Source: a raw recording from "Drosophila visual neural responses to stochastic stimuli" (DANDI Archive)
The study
The authors change ion channel expression in single cell types of the fly motion-detection circuit and ask how the timing of excitatory and inhibitory inputs relates to the speed tuning of the direction-selective T4 and T5 cells. Mi1 is a medulla neuron that excites T4.

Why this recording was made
It is one of many recordings, and this fly is a control (Mi1_GC6f, female, no manipulation listed). Others in the set carry a dominant-negative Shaker potassium channel or para sodium channel RNAi in Mi1. The optic lobe of a living fly was imaged by two-photon microscopy (930 nm) during visual stimulation. Mi1 neurons express GCaMP6f, brighter when calcium rises. One greyscale fluorescence panel; no label names the structures. The clip runs 0 to 59.69 s in 195 frames, each averaging 4 raw frames (about 0.31 s per frame, using the stated 13 Hz; the series header says 3 Hz, taken as an error). It is an excerpt, raw frames 6321-7100 of 10105, lightly smoothed, with fixed contrast and gamma 0.9. Stored frames appear already motion-corrected, so black margins and jumps may occur; bleaching is not corrected. Stripes or uniform flicker are probably stray stimulus light. Stimulus content and times in this clip, scale and orientation are not recorded.

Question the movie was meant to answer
How does calcium in Mi1 neurons of an unmanipulated fly vary over time during a visual-stimulus session?

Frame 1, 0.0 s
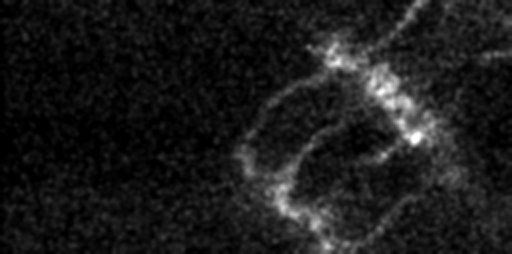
Mi1 is a columnar neuron of the fly medulla, with roughly one cell for each point in visual space. From other work, its cell body lies in the outer cortex and its neurite runs inward through the medulla, with dendrites in layers M1 and M5 and its output arbor in M9–10. Its lamina input L1 signals light decrements with glutamate, and chloride channels invert that sign, so brightening releases Mi1 to depolarize. The inversion is shared between synapses: ON responses need the glutamate-gated channel GluClα in the fly, but survive its loss from single cell types, and GABA receptors contribute (PMC6845231). Calcium then enters, and Mi1 excites T4 dendrites in M10. Potassium and sodium channels can shape how fast that excitation rises and falls. This unmanipulated fly supplies the normal calcium time course.

Here GCaMP6f fills two tiers of Mi1 arbors, a dense beaded band and a second, curved band, joined by thin neurites that are probably the columnar axons. Processes also leave the dense band on its far side, so it is not where the cells end. That would fit the middle layer, M5, with the curved tier being either M1 or M9–10, but without labels this is a guess. Clustered varicosities are brightest, especially one at the end of the dense band, which could reflect higher calcium or simply more membrane and indicator. One frame gives no baseline, so whether Mi1 is resting or responding remains open.

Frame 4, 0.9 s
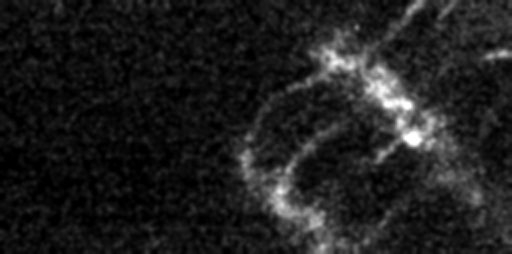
Mi1 calcium may be starting to rise across the whole imaged patch. The dense tier brightens by nearly a fifth between 0.0 and 0.9 s, the curved tier by about a tenth, and the thin neurites between them by slightly less. The mid-band varicosity, next along from the end one, gains most, close to 30%, and the end varicosity becomes brighter and broader. A gain shared by both arbor layers and the axons is what a depolarizing Mi1 should show, as inhibition lifts and voltage-gated channels admit calcium throughout the cell. Many columns rising together would fit brightening over much of the field. The stimulus is unknown, so that link is a guess.

Tissue movement is a serious alternative. In the same second a small varicosity farther along the dense tier and a thin process beyond it roughly double in brightness, as if a different slice of the tissue had come into view. A modest change in imaging depth could lift the whole pattern as well. A calcium rise would be better supported if both tiers later dimmed together while the fine structure stayed the same.

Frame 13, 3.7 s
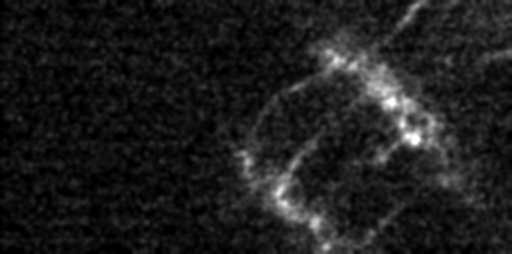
Mi1 calcium may be falling back toward the end of this interval, in both tiers. The dense tier peaks at 1.2 s, stays within about a tenth of that until 3.1 s, then drops to about a fifth below it by 3.7 s. The connecting neurites fall by a similar fraction, and the curved tier, still high at 3.4 s, loses about a tenth in the last step. The fall is therefore not confined to the end varicosity or its neighbours. Returning inhibition would close Mi1's voltage-gated channels everywhere in the cell, while pumps clear what entered.

GCaMP6f usually decays within about a second, so brightness held for two seconds would need continuing calcium entry. Mi1 can supply that: in other flies a light step gives a transient followed by a plateau that lasts until the light goes off (PMC13211874). But the end varicosity was bright from the start, so it is probably also rich in indicator.

Focus still contributes, because the ring of processes beside this varicosity sharpens and blurs from frame to frame. The small varicosity farther along the tier fades over about a second after 1.2 s, as either a short transient or a slice leaving focus would.

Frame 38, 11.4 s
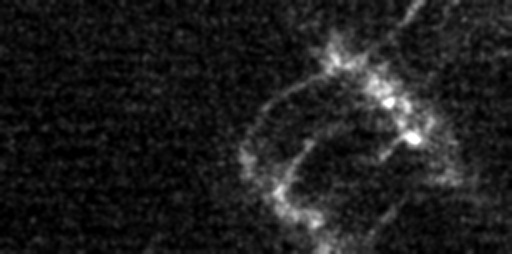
Mi1 dims briefly in both layers at once, then recovers to a fairly steady level. At 4.0 s the dense tier, the curved tier and the thin neurites are all 20–30% below their levels at 1.2 s, and most of the loss is made up by 4.6 s. Both the mid-band and end varicosities take part. A loss shared by several columns and by arbors at two depths fits a fall in excitation across the population, as inhibition returned and then lifted. Depth movement could dim everything as well, so the cause is not settled.

The curved tier also dips by nearly a fifth near 8.0 s and climbs by about a third to 9.5 s, while the dense tier barely changes. One depolarizing cell should not show that mismatch, so a tilt of the tissue, different cells in the two tiers, or calcium local to a layer could explain it.

From 8.6 to 11.4 s the dense tier holds nearly level and the end varicosity stays bright, probably through abundant indicator, high resting calcium or both. Responses shorter than a frame would be blunted.

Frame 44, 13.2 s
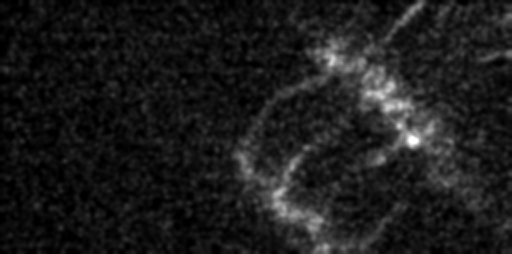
Mi1 calcium may be falling across both layers at the end of this interval. The dense tier holds within a few percent until 12.6 s, then loses about 16% by 13.2 s; the curved tier loses a similar share in the same two frames, and the neurites dim slightly. The mid-band varicosity falls by about a quarter and merges into its neighbours, while the end varicosity loses less and stays the brightest point, again fitting abundant indicator or high resting calcium. The brief loss of a distinct mid-band peak at 12.0 s was not part of a steady decline.

If this is calcium, inhibition has returned over several columns, so Mi1's calcium channels close in both arbor layers while pumps clear what entered. A fall over about 0.6 s suits GCaMP6f. Tissue movement remains possible, because the end varicosity's neurite changes appearance and a thin process beyond the dense tier comes and goes, and a shift in depth would also dim both tiers.

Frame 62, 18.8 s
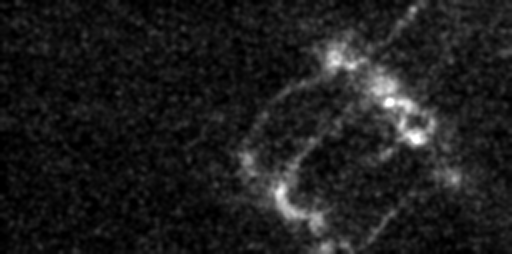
Mi1 recovers in both layers from the dip at 13.2 s. The shared low point is at 13.5 s, and by 14.2 s the dense tier, the curved tier and the neurites have each regained about a tenth. The dip was therefore brief, and it involved arbors in several columns and at two depths together, as a short pause in excitation would, although a momentary change in imaging depth cannot be excluded.

After that Mi1 holds a fairly steady level until 18.8 s, with no further change as large. The mid-band varicosity is mostly bright from 16.9 s, weakening briefly at 17.5 s, while the end varicosity stays bright with little trend. This could be repeated calcium entry in one site, but the differences are close to frame-to-frame flicker.

Focus explains some of the finer change. The ring of processes beside the end varicosity is distinct at 15.1 s, weaker at 16.0 s and sharp again at 18.8 s, probably fine Mi1 branches moving through the focal plane. At 18.8 s the bend of the curved tier is bright while its attached neurite is fainter, so that local gain is not clearly calcium.

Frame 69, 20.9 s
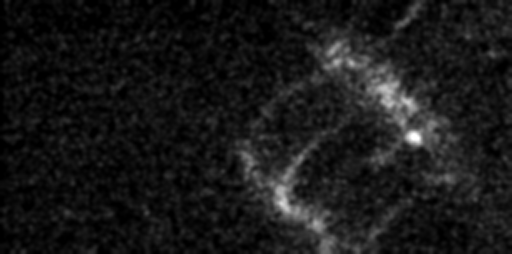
Mi1 begins to dim in several columns at once. The dense tier holds until 20.3 s within a tenth of its earlier level, then drops to almost a quarter below it by 20.9 s; the cluster at the opposite end, the mid-band varicosity and, less strongly, the end varicosity all take part. The curved tier wavers and ends about a tenth lower. This could be excitation being withdrawn from many Mi1 cells as inhibition returns, with pumps clearing calcium over the following fraction of a second.

Movement contributes to the last step. The mid-band varicosity is a distinct spot to 20.3 s, elongates at 20.6 s and merges into a diffuse band at 20.9 s, the ring of fine branches vanishes, and the outer arched neurite and the end varicosity's neurite fade. Falling calcium would dim these processes but should not blur the arbor within 0.3 s, so some shift in focal plane probably adds to the dimming. The end varicosity remains a compact spot, so the plane has not left the whole tier.

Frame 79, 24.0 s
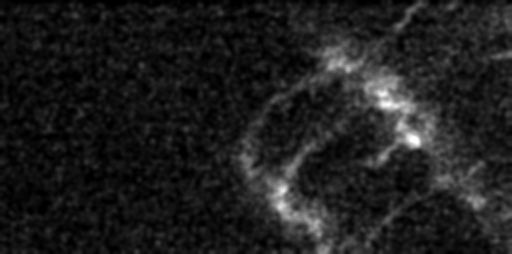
Mi1 goes through a dip and recovery shared by both layers, the largest shared change so far. The dimming that began before 20.9 s bottoms out at 21.8 s, when the dense tier is about 27% and the curved tier about 20% below 20.3 s. By 24.0 s both tiers and the connecting neurites have regained nearly 40% from that low. Arbors in several columns, at two depths, move together, as expected if inhibition held Mi1's calcium channels closed and then lifted.

The detail at the low point favours a real fall. At 21.5–22.2 s the end varicosity is dimmer but still compact, and its neurite stays visible. At 22.5 s it does lose its peak while the ring of fine branches beside it sharpens, so a focus shift is added to the recovery. A change in depth that dims everything cannot be excluded without a reference dye.

A varicosity farther along the dense tier, probably in a neighbouring column, brightens about fourfold by 24.0 s, with the farthest connecting neurite reaching its cluster. The dense tier therefore extends beyond what I called its end. A thin process beyond the tier also strengthens, so this gain may partly be a new slice of tissue.

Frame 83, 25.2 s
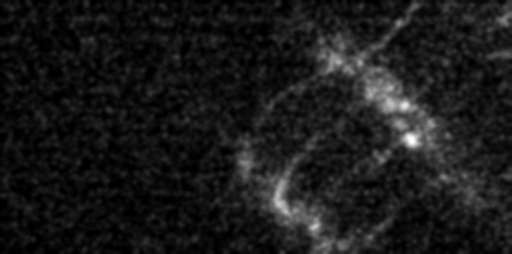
Mi1 eases back in both layers after the recovery at 24.0 s. By 25.2 s the dense and curved tiers have each lost about 14%, and the connecting neurites somewhat more. The mid-band varicosity falls by about a quarter, while the end varicosity loses less than a tenth and stays bright. If this is calcium, entry has slowed in many Mi1 cells as inhibition returns, and pumps are clearing the rest. The unequal losses could reflect separate columns, or more indicator in the end varicosity.

The neighbouring varicosity fades over about a second, the pace expected of GCaMP6f after a short calcium entry. However, its fine branches look different in each frame and its neurite stops reaching it from 24.3 s, so leaving the focal plane would explain the fading as well.

The curved tier's bend changes from beaded to a smooth neurite at 25.2 s, which points to a different slice of the arbor. That slice shows a thin process running right up to the dense tier, close to where the outer arched neurite enters. The two are probably parts of one Mi1 trunk passing through this layer, though the join is not resolved.

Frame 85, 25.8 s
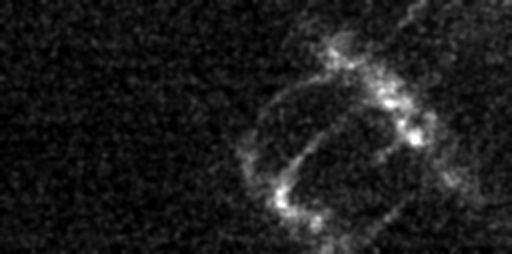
Mi1 brightens in both tiers at once, reversing the easing at 25.2 s. Within 0.6 s the dense tier, the curved tier and the neurites between them each gain about a fifth. The mid-band varicosity regains a compact peak, the end varicosity brightens too, and the bend of the curved tier becomes bright and beaded. A depolarizing Mi1 would admit calcium in all its arbor layers, so a paired rise this fast is what released inhibition should produce, probably in several columns together.

A return to an earlier focal plane explains it about as well. The outer arched neurite and the ring of fine branches sharpen, the haze of the neighbouring cluster partly reappears, and the thin process beyond the dense tier no longer reaches it. Such mixed gains and losses show that some movement occurred, though they do not account for every part brightening by the same share.

The neurite from the bend is now clearer along its path toward the mid-band varicosities, probably one Mi1 axon linking the two layers, though its last stretch stays faint.

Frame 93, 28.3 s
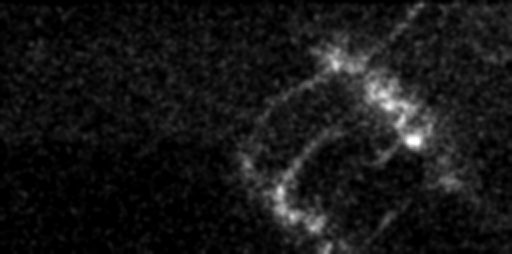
Mi1 shows no smooth decline here; the clearest change is a late drop in the curved tier. The dense tier eases by less than a tenth over the interval. The mid-band varicosity peaks at 26.2 s but is equally strong again at 27.1 and 27.7 s, before weakening and losing its strong peak by 28.3 s. Between 27.7 and 28.3 s the curved tier and the connecting neurites lose nearly a fifth, with the bend dimming most, while the dense tier as a whole loses only a few percent and the end varicosity stays bright.

Returning inhibition could close Mi1's calcium channels, but one hyperpolarizing cell should dim in both its layers. The tissue also shifts sideways slightly at 28.3 s, so a tilt that moves the curved tier out of focus is the simpler reading. Calcium confined to one layer would need the same structures to stay in view.

The thin process beyond the dense tier reaches it again at 27.1 and 28.3 s, near the outer arched neurite's entry, strengthening the idea of one trunk.

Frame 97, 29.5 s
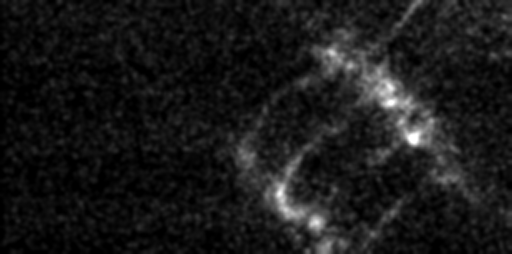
Mi1's curved tier recovers steadily, regaining about a fifth from 28.3 to 29.5 s, while the dense tier first dips by about a tenth at 28.6 s and then returns to its starting level. The end varicosity follows that dip and recovery, and the mid-band varicosity shows a compact peak at 28.6 s, weakens at 28.9 s and is bright again by 29.5 s. Both layers therefore finish rising together, which could be renewed calcium entry as inhibition lifts, but they did not fall together, so a response of the whole cell is not clear.

Movement offers an alternative. The end varicosity's neurite and the outer arched one fade by 29.5 s while the thin process beyond the dense tier sharpens, so different parts of the arbor are entering and leaving focus.

At 28.6 and 28.9 s the neurite from the bend can be followed faintly almost to the mid-band varicosities. That strengthens the idea that one Mi1 axon links these two layers.

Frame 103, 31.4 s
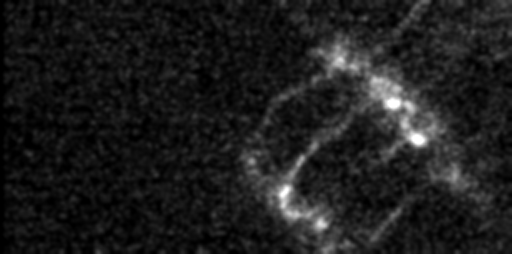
Mi1 brightens modestly in both layers at the end. Until 30.5 s the two tiers show no trend. At 30.8 s the curved tier and the end varicosity dip for one frame, and by 31.4 s the dense tier has gained about 12%, the curved tier about 17% and the connecting neurites about a fifth. The mid-band varicosity, already fairly bright, becomes a compact spot about 12% brighter in the last step, and the bend of the curved tier brightens as well. The ring of fine branches is distinct at both times, which weakens a simple focus explanation. If inhibition has just lifted, voltage-gated channels could admit calcium in both arbors of a depolarizing cell, and probably in its neighbours.

However, much of the curved tier's gain only restores the level before its dip, and the farthest connecting neurite reappears after nearly vanishing at 31.1 s, so movement remains a strong alternative. A rise that lasts or decays smoothly with the ring in view would be better evidence.

The link between these arbors is firmer: the neurite from the bend can be followed almost continuously to the dense tier beside the mid-band varicosity at 31.4 s, and more faintly at 29.8 and 30.5 s. It is probably one Mi1 axon.

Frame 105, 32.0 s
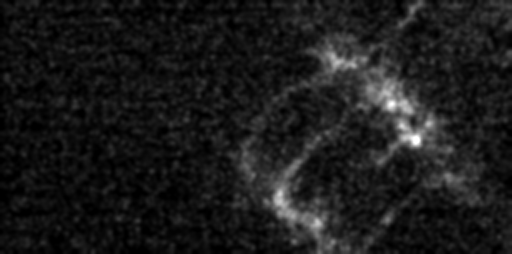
Mi1 falls back after the rise at 31.4 s, in both layers. By 32.0 s the dense and curved tiers have each lost about 15% and the connecting neurites about a fifth. The mid-band varicosity loses about a quarter, the curved tier's bend loses its bright bead, and the end varicosity dims by about a tenth, so the fall extends beyond one varicosity. A decline over about 0.6 s suits GCaMP6f after brief calcium entry: inhibition would return, voltage-gated channels would close and pumps would clear the calcium.

The first step partly meets my test, since the ring of fine branches is still in view at 31.7 s. The second does not: by 32.0 s the ring has opened into separate branches, and the outer arched neurite and the upper stretch of the probable Mi1 axon fade, so the arbor has probably shifted through focus. A small transient shared by both tiers is plausible, but movement could still produce it.

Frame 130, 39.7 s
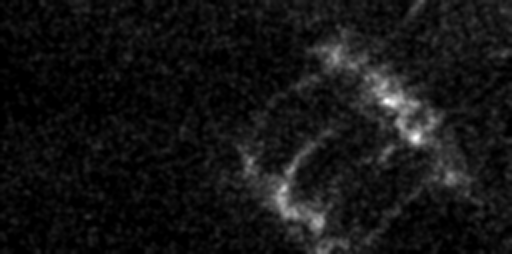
Mi1 rises and falls modestly in both layers several times. The dense and curved tiers have each gained about a tenth or slightly more by 32.9–33.2 s, then lose about 12% by 34.5 s and more by 34.8 s. The ring of fine branches stays in view from 33.2 to 34.5 s, which favours calcium somewhat: inhibition could lift across neighbouring columns, then return as pumps clear what entered. The curved tier's bend is slightly brighter at 34.5 s although its tier as a whole is dimmer, so some local focus change is also present.

Both tiers recover by about 36.3 s, weaken near 37.5 s, reach another shared peak at 38.2 s and lose roughly 15% by 39.7 s. The mid-band and end varicosities are brightest together at that peak; by 39.7 s the mid-band one is compact but not especially bright. Repeated changes over a second or more could be slow fluctuations in the light falling on these columns, but without stimulus times small movements in depth would look similar. The probable axon from the bend reaches close to the dense tier until 38.5 s, then loses its upper stretch, which is probably focus.

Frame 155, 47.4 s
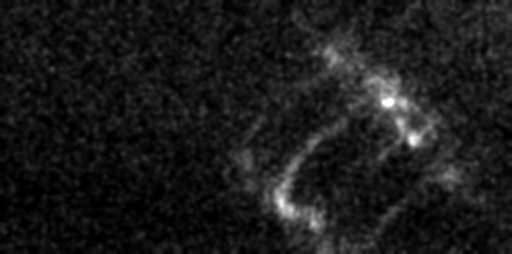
Mi1 dims and then brightens in both layers, one of the clearer shared changes. After a mild high near 41.5 s, the dense tier loses nearly a quarter by 42.8 s and the curved tier about a tenth, lower still at 42.5 s. Both stay low for about two seconds. By 45.5 s the dense tier has regained about 30% and the curved tier about 25%. The mid-band varicosity gains a third in a single frame, from 44.9 to 45.2 s, and the end varicosity, weakest at 44.9 s with its neurite still clear, rises in the same step. Inhibition could have held Mi1's voltage-gated channels closed across several columns, then lifted quickly. The two tiers recover together rather than one after the other, as a depolarizing Mi1 should.

Both tiers then vary around a fairly high level to 47.4 s. Against calcium, the ring of fine branches changes form from frame to frame, and by 47.4 s the outer arched neurite fades as the probable Mi1 axon strengthens and reaches almost to the mid-band varicosity. Some change in focus is therefore mixed in.

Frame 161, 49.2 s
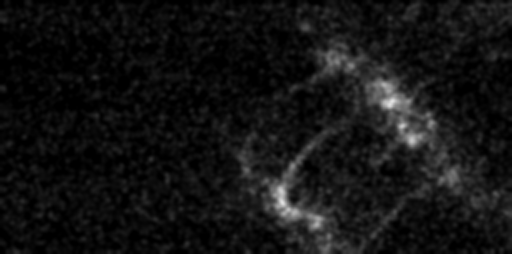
Mi1 calcium may be falling gradually in the dense tier, which loses about 15% from 47.4 to 49.2 s. The mid-band varicosity is compact and bright through 48.0 s, then weaker, and by 49.2 s lacks a strong peak, while the end varicosity declines mainly after 48.6 s. The ring of fine branches is in view at 47.7, 48.9 and 49.2 s, which favours calcium somewhat: returning inhibition could close Mi1's channels while pumps clear what entered. A decline over more than a second is slow for one brief GCaMP6f transient, however, so entry would have to taper. The curved tier shows no matching fall, ending where it began after a small rise at 48.3 s, and both the end varicosity's neurite and the upper stretch of the probable Mi1 axon fade at 49.2 s, so focus may contribute to the last step.

At 48.6 and 48.9 s the outer arched neurite runs almost continuously from the opposite-end cluster to a faint arbor beside the curved tier. It is probably a second Mi1 axon, linking the same two layers in a neighbouring column.

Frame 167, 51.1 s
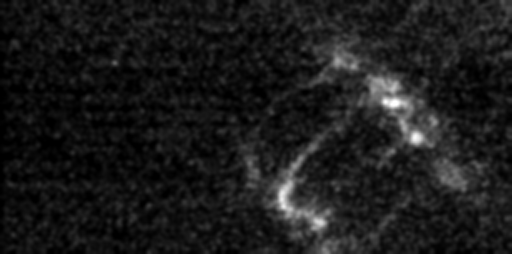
Mi1 recovers across both layers by the end, reversing the decline at 49.2 s. The dense tier gains about 17% and the curved tier about 14% by 51.1 s. The mid-band varicosity regains a compact peak by 49.8 s, and the end varicosity is also stronger through 50.2 s. Both weaken at 50.5 s, together with a smaller dip in the curved tier, and recover by 51.1 s, when the bend is brighter as well. Columns losing and regaining inhibition together could do this, and the curved tier now joins the rise. A single-frame dip, however, is no larger than the usual flicker.

Movement is also evident: the probable Mi1 axon looks kinked at 49.5 s, stops short at 50.2 s and is smooth at 50.8 s, far too fast for a neurite to remodel. At 50.8 s it runs continuously from the bend to the dense tier beside the mid-band varicosity, the clearest support yet for one cell linking these layers.

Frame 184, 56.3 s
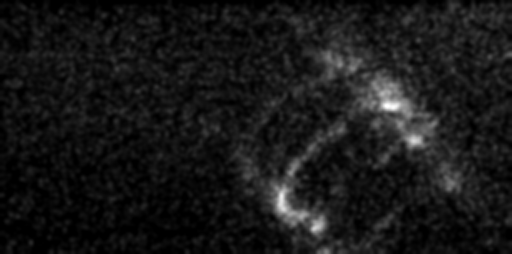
Mi1 fluctuates around a fairly steady level here until a mild shared easing at the end. From 54.8 to 56.3 s the dense tier loses about a tenth and the curved tier about a sixth, as slowly returning inhibition could produce. Within the dense tier, the two prominent varicosities part ways: the mid-band one is at its brightest from 52.9 to 55.1 s, then dips at 55.4 and 56.0 s, while the end one settles about a tenth below its level at 51.1 s. Its neurite is clear at 54.5 and 55.4 s, so calcium could have fallen at that site alone. But the probable Mi1 axon reaches nearly to the dense tier at 54.5 s and stops short at 52.9 and 56.3 s, so focus is still shifting.

A slower loss has also built up. Compared with the first ten seconds, the end varicosity is about a third dimmer, and the opposite-end cluster and outer arched neurite about half, while the mid-band varicosity and the bend have barely changed. Bleaching alone should dim them all, so the imaged plane has probably drifted away from some cells, and this decline should not be read as falling calcium.

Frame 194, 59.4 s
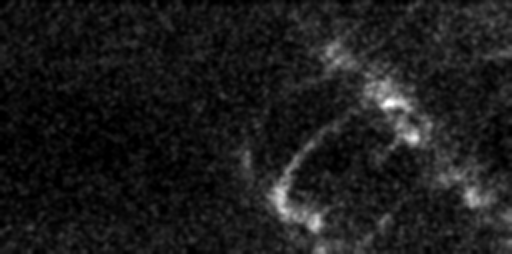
Mi1 stays dim, then brightens abruptly at the very end. From 56.6 to 59.1 s the dense tier runs 10–20% below its level at 56.3 s, starting as the tissue shifts sideways slightly, so focus may explain part of that. At 59.4 s both tiers rise together: the dense tier and the mid-band and end varicosities gain roughly a fifth to a quarter in one frame, and the curved tier about 14%. Inhibition lifting from many columns would produce such a shared step.

The largest gain is in the neighbouring arbor. A varicosity farther along the dense tier, barely above background until 59.1 s, brightens more than threefold. The same site stood out near 0.9 and 24.0 s, when both tiers were also rising, so it may be a cell that responds strongly with the rest. Each time, though, a thin process beyond the dense tier strengthened as well, and here the column's probable neurite shrinks from a long process at 58.5 s to a short, swollen piece. The tissue may therefore tilt the same arbor into focus each time. Without a decay or stimulus times, this stays a possible response.

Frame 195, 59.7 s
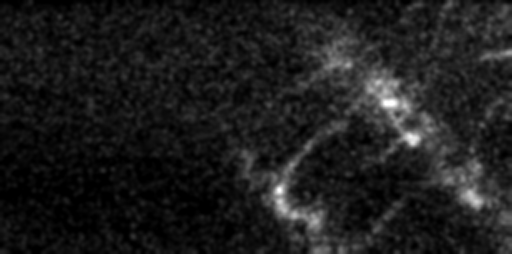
Mi1 keeps brightening in the dense tier, by about a further sixth in 0.3 s, while the curved tier holds near its level at 59.4 s. The mid-band and end varicosities and the band beside them all gain, so the change is not confined to the neighbouring column. There the bright varicosity also strengthens slightly. Continued calcium entry as inhibition lifts would suit this, and so would GCaMP6f carrying one entry across two frames. The clip ends before any decay could test it.

A tilt of the tissue is at least as likely for the neighbouring arbor. A thin process beyond the dense tier, faint for most of the clip, stands out sharply in the same frame, and the overall pattern of branches now differs more from the preceding seconds than at any earlier time. The probable Mi1 axon loses its upper stretch while the outer arched neurite sharpens, so the focal plane has moved.

Fine branches from the mid-band varicosity now appear to converge on a process reaching the end one. The two may belong to one Mi1 arbor, or to overlapping neighbours, so treating them as separate columns was too confident.

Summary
Mi1 carries brightness increments to T4. From other work, brightening lifts inhibition that begins with glutamate from L1 and also involves GABA (PMC6845231); Mi1 depolarizes, calcium enters and acetylcholine is released in M10. Here GCaMP6f shows two tiers of Mi1 arbors joined by probable axons. Processes leave the dense tier on both sides, so it may be M5, with the curved tier M1 or M9–10.

Mi1 fluorescence rose and fell together in both tiers and the axons, by modest amounts. Shared dips came at 4.0, 13.5, 21.8 and 42.5–42.8 s, and shared rises led to 1.2, 24.0, 25.8, 31.4 and 45.5 s; a last rise began at 59.4 s. The deepest, at 21.8 s, took 20–27% from both tiers and recovered by 24.0 s. On top of this lay a slow, uneven loss: the end varicosity dimmed by about a third and the outer arched neurite by half, while the mid-band varicosity and the bend barely changed. That suggests drift of the imaged plane, plus perhaps bleaching. A neighbouring varicosity brightened sharply near 24.0 and 59.4 s. My links to inhibition are inferences, because the stimulus is unknown.

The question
Partly. After removing the slow trend, the two tiers varied by about 7% and closely followed each other (correlation 0.70), and thin neurites followed both. The changes outlasted single frames, fading over roughly a second, and did not follow sideways movement or background light. Small calcium changes shared by many Mi1 cells would look like this. So would slight movement in depth, and branches visibly entered and left focus, at 20.9, 22.5 and 59.7 s for example. There was no regular rhythm. Another control fly in the set shows what a strong response looks like: both tiers and nearby cell bodies rise and fall together about threefold, staying high for several seconds. Nothing that large and widespread happened here, so this fly was weakly driven or the clip has little effective stimulus. Without stimulus times or a reference dye, response size and kinetics cannot be assigned, and subsecond events are blunted.

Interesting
1. Both tiers dipped and recovered together, most clearly at 21.8 and 42.5–45.5 s. This could be a change in excitation across many columns. The shared change is well supported, its cause is not. Co-expressing a calcium-insensitive red protein would separate calcium from depth movement, and stimulus times would show whether it is visual.

2. The tiers sometimes differed: the curved tier dipped near 8.0 and 28.3 s with little change in the dense tier, although a probable axon joins them (clearest at 50.8 s). Calcium might be partly local to a layer, but tilt or different cells could explain it. Labelling a single Mi1 and imaging both layers in a fast volume during flashes would test this.

3. The neighbouring varicosity brightened about fourfold near 24.0 s, fading over about a second, and again at 59.4–59.7 s, when both tiers also rose. It could be a strongly responding cell, but a thin process beyond the tier appeared each time, which fits tilt into focus. The next raw frames, receptive-field mapping and a structural marker would test it.

